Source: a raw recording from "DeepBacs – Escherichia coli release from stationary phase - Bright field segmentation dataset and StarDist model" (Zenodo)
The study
The authors deposited bright-field images of live E. coli with hand-annotated masks, and a StarDist deep-learning model trained on such images to segment the cells. The live time series comprise seven positions from one acquisition, all under one condition, with no separate control.

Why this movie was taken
It is one of those seven series, not chosen for any event. It shows wild-type MG1655 (CGSC #6300) from an overnight culture, released from stationary phase. Grey is transmitted light in one focal plane (100x 1.49 NA oil objective); there is no fluorescent marker. There are 20 frames at a nominal 2 min interval, 0 to 38 min from the start of imaging. The field is 480 x 480 px, about 51 µm wide at the authors' 0.106 µm per pixel; the file header says 0.158. The delay between release and the first frame, medium, mounting and temperature are not given; no stimulus during imaging is recorded. The series was stabilised with StackReg and cropped to the centre, so drift is partly removed. Contrast is fixed throughout. Focus varies across the field and between frames, changing how dark or sharp cells look. The dark smudge at upper left and specks recurring across fields are probably dirt in the optics.

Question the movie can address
What, if anything, changes in the size, shape, number or position of individual cells during these 38 min?

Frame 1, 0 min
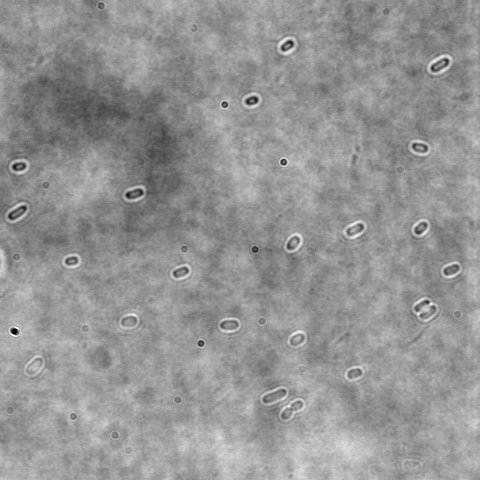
These are wild-type *Escherichia coli* leaving stationary phase. Each cell is a rod enclosed by a peptidoglycan wall, seen without label because its dense cytoplasm and envelope refract light. From other work, starved *E. coli* divide with little growth and end up short, while RpoS and (p)ppGpp restrain growth and many ribosomes hibernate. When nutrients return, cells pass through a lag in which they rebuild their capacity for protein synthesis. MreB-guided wall synthesis then lengthens the side wall at nearly constant width, and FtsZ later directs a septum at midcell. Lag often varies between sister cells, so following individuals can show who elongates, when, and whether division follows.

Here a little over twenty cells lie sparsely, mostly alone, as stubby rods roughly 1.5 to 3 µm long at the authors' scale. That fits a population still close to its stationary-phase form, with no microcolonies yet. One pair is joined end to end at a narrow waist, probably sisters late in division or not yet separated; a second pair lies side by side and may simply be neighbours. The paler outlines are probably cells at another focal height, so paleness need not mean lysis. One frame cannot show whether any cell is growing; length over time will be the test.

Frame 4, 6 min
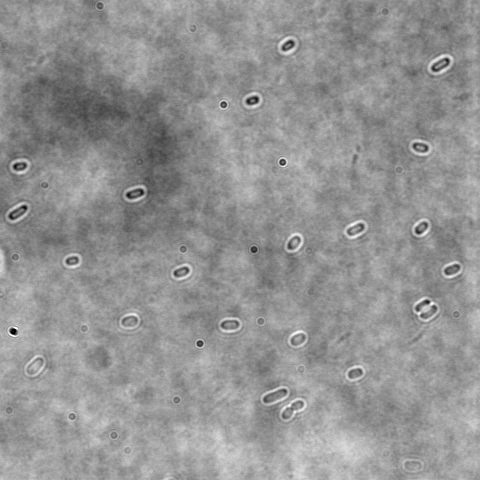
The cells still look to be in lag: over these 6 min none visibly lengthens, divides or lyses, and the same individuals remain. Their average length differs from the start by only about 1%, too little to tell slow growth from none. For scale, a 2 µm rod doubling every 20 min, as *E. coli* can in rich medium at 37 °C, would gain about 0.4 to 0.5 µm in this time. Such fast elongation is therefore excluded. Underneath, they are probably rebuilding ribosomes and metabolism before wall synthesis speeds up, but bright field cannot show this.

The end-to-end pair keeps its narrow waist without parting, so its septation is slow, paused, or already complete with the sisters still touching. Each rod also keeps its orientation and its place among its neighbours, so the cells are held by the mount or surface rather than swimming. The palest rod becomes slightly clearer without changing place, which could be a small change in focus and does not suggest lysis.

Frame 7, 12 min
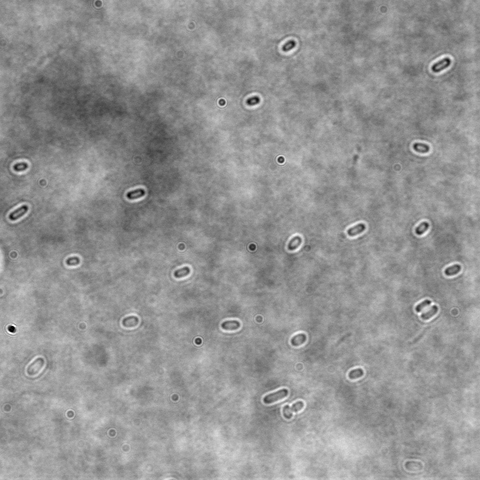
The end-to-end pair breaks its alignment between 8 and 10 min: one sister turns by about 45° roughly around its own middle while its partner turns by only about 13°, and both then hold still at 12 min. Its septal end no longer faces the partner; the partner's pole now rests against its flank. The narrow bridge between the two is therefore gone, and a continuous septal wall would not allow this, so septation was probably already complete with the sisters only clinging together. In *E. coli*, the amidases AmiA, AmiB and AmiC split the septal peptidoglycan and Tol-Pal helps draw in the outer membrane (PMC12440217); here the last links probably gave way. Stress stored in the wall, thermal motion or fluid flow could have supplied the push, and two unrelated cells in contact remain possible.

The other rods keep their orientation and show no new waist. Their mean length has risen by only about 2 to 3% since the start, so the population is at most beginning to elongate, far more slowly than growing *E. coli* would.

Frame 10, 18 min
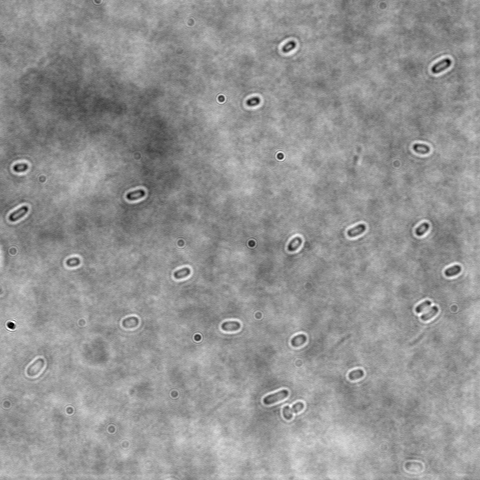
The population lengthens very slowly, if at all, in this interval. No rod constricts, divides or lyses, and the side-by-side pair keeps its arrangement, but the mean length now stands about 2 to 4% above the start, with roughly half the rods measurably longer. A 2 µm rod doubling once an hour would have gained about 0.45 µm, or 23%, so the cells grow far more slowly than that. This fits cells near the end of lag, when ribosome reactivation and metabolic rebuilding are probably under way and wall synthesis is only starting. Scarce nutrients or low temperature, neither documented, could also keep elongation this slow.

The separated sisters keep their new arrangement throughout, one pole against the other's flank. Two cells loosely hinged together should keep wobbling with thermal motion, so the turn was probably a single release, after which the cell stuck to the surface again. The small round specks shift together relative to the cells, as fixed dirt would after drift correction, so they are unlikely to be minicells or swimming bacteria.

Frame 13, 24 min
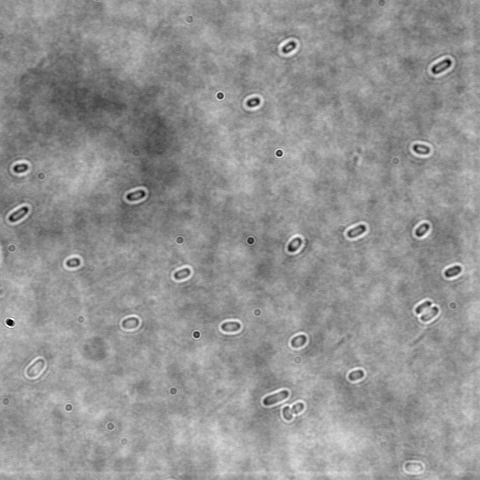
The rods are now elongating: between 18 and 24 min their mean gain in length since the start roughly doubles, from about 2% to at least 4%, and nearly every measured rod is longer than at 0 min. Elongation along the long axis exceeds the change across the rod, as expected when MreB-guided synthesis inserts new material in the side wall; a halo broadened by focus would add equally to both. The pace is still slow, since a cell doubling every 90 min would have gained about 20% by now, and no rod has constricted, divided or lysed. Gradual exit from lag is the simplest reading.

In other work, wake-up can be nearly uniform after a short stationary phase and becomes varied after a longer one (PMC8858994). Here almost all rods lengthen together, which argues against a large dormant or dead fraction. Slight swelling from water uptake could contribute, but would not by itself explain why length increases more than width. The separated sisters hold their new angle, further supporting a single release followed by re-adhesion.

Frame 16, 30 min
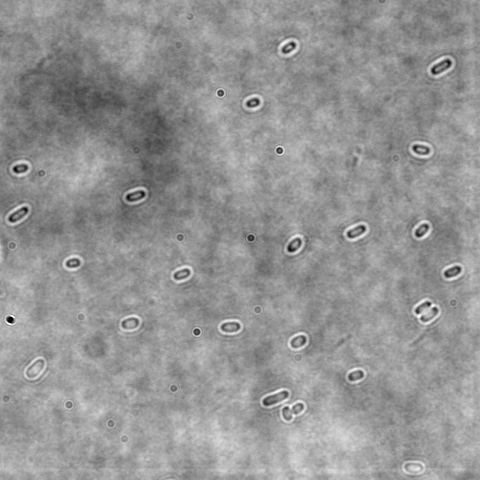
The rods keep elongating between 24 and 30 min, reaching a mean gain of about 6 to 10% since the start, with no division, lysis or loss. Longer rods tend to add more length, as they should if new wall is inserted all along the side wall, although individuals differ. A doubling time of 2 h would have given 19% by now, so growth averaged over the whole 30 min is still slow, because most of the gain has come since about 18 min.

The longest rods, up to about 3 µm, show no midcell waist, so elongation has restarted without visible division. In other work, starved *E. coli* given glucose make protein, RNA and DNA well before they divide, and the first division waits for enough FtsZ to build up (PMC6217170). These cells fit the early part of that order. Rod outlines also read slightly broader, but focus could produce that, so a true change in width stays uncertain. The separated sisters and the side-by-side pair hold their arrangement.

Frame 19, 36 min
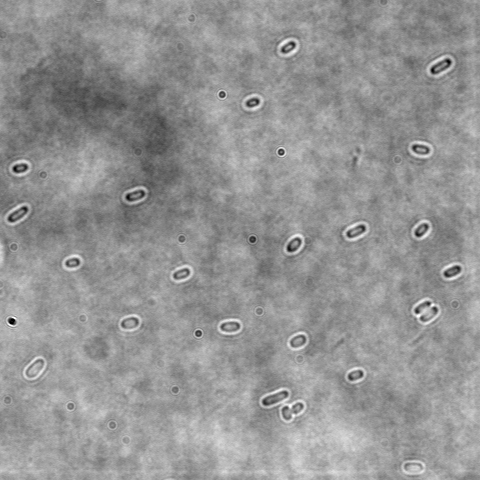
The population is now clearly growing: between 30 and 36 min the rods add about another 2 to 3% in length, bringing the mean gain to roughly 8 to 13% since the start, and every measured rod is longer. Lengthening is faster than in the first 18 min, so the cells are accelerating out of lag rather than resting in it. At this later pace a rod would need about 2.5 to 3 h to double, still slow for *E. coli*, so the machinery for growth is probably only partly rebuilt. Limited nutrients or a cool stage could also hold the rate down.

The cells share this course, though some have gained about three times as much as others. In other work, MG1655 sampled after 12 h and placed on fresh LB resumed growth almost all at once and took about an hour to reach full speed (PMC8858994), and this gradual, shared start resembles that. No rod constricts, divides or lyses, so lengthening so far runs ahead of septum formation. Both contacting pairs keep their arrangement.

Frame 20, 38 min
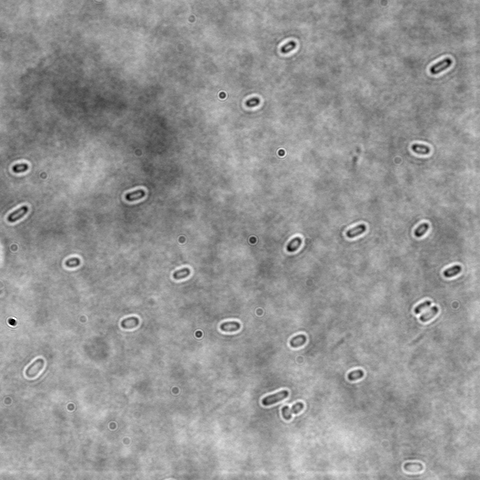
The cells end the movie elongating, not at rest. Between 36 and 38 min the small upward trend continues, and the rods are now on average about 9 to 15% longer than at the start, the lower figure after removing any broadening shared by length and width. Every measured rod has lengthened, by at least 4 to 13%. These are fractions of each cell's own length, so they hold whichever pixel size is correct. No rod has constricted, divided or lysed, and both contacting pairs hold their arrangement.

For the movie's question, number does not change, size increases slowly and at a rising pace, and shape changes mainly by elongation. In position, only the end-to-end pair is rearranged, between 8 and 10 min. The simplest account is a population leaving lag, in which side-wall synthesis has resumed and FtsZ-driven septation has not yet followed. Water uptake may add a little to the volume. Loss of viability cannot explain steady lengthening across the field. Longer imaging should show whether the rate keeps rising and when the first septa form.

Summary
*E. coli* leaving stationary phase must rebuild ribosomes and metabolism before MreB-guided wall synthesis lengthens the rod and FtsZ builds a septum. That sequence comes from other work; this unlabelled movie shows only outlines and contacts. Two dozen short rods, roughly 1.5 to 3 µm long, are present at 0 min and the same individuals remain at 38 min. None divides, forms a new constriction or lyses. They do elongate: mean length rises by only about 2 to 4% in the first 18 min, then faster, to about 9 to 15% by 38 min. All 19 rods that could be measured lengthen. The population is therefore probably leaving lag gradually, with elongation resumed and division not yet reached.

The one abrupt event is in the end-to-end pair. Between 8 and 10 min one partner turns by about 45° and the other by about 13°, so that a pole of one rests against the flank of the other, and they stay so to the end. This fits sisters whose septum was already complete and whose last links gave way. The side-by-side pair and the other rods hold their places, probably stuck to a surface.

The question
The movie answers most of this. Number is clear: the same cells are present throughout, with no division or loss. Position is also clear: only the end-to-end pair rearranges, between 8 and 10 min; drift correction could hide a movement shared by all cells. Size increases: lengthening exceeds the change in width, persists after allowing for focus, and appears at a similar level (about 8 to 10%) in three other fields of the same acquisition, while fixed specks do not change size. Shape changes mainly by elongation, without new waists. Width reads slightly greater too, but focus could account for that. The cause of the slow pace stays open, because medium and temperature are not given and there is no control without growth.

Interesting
1. Nearly all rods begin to lengthen together and accelerate, with no clear dormant fraction. In other work, MG1655 after 12 h of culture restarts this way on fresh LB, whereas older cultures split into immediate, delayed and nongrowing cells (PMC8858994). Confidence is high for lengthening and moderate for acceleration. Longer imaging of cultures of known age would test whether uniformity depends on time in stationary phase.

2. The end-to-end pair rearranges once and then stays put. This could mean late daughter separation at a time of very little growth, followed by re-adhesion. I am sure of the turn, moderately sure of separation and unsure of its cause. Faster imaging with membrane and wall dyes, in wild type and amidase mutants, would test it.

3. The palest rod, near the lower edge, goes from almost invisible at 0 min to a clear outline by 24 min, while most cells change less. It may be settling onto the surface, or simply refocusing; low cytoplasmic density is also possible. Confidence is low. Z-stacks and a viability dye would distinguish these.

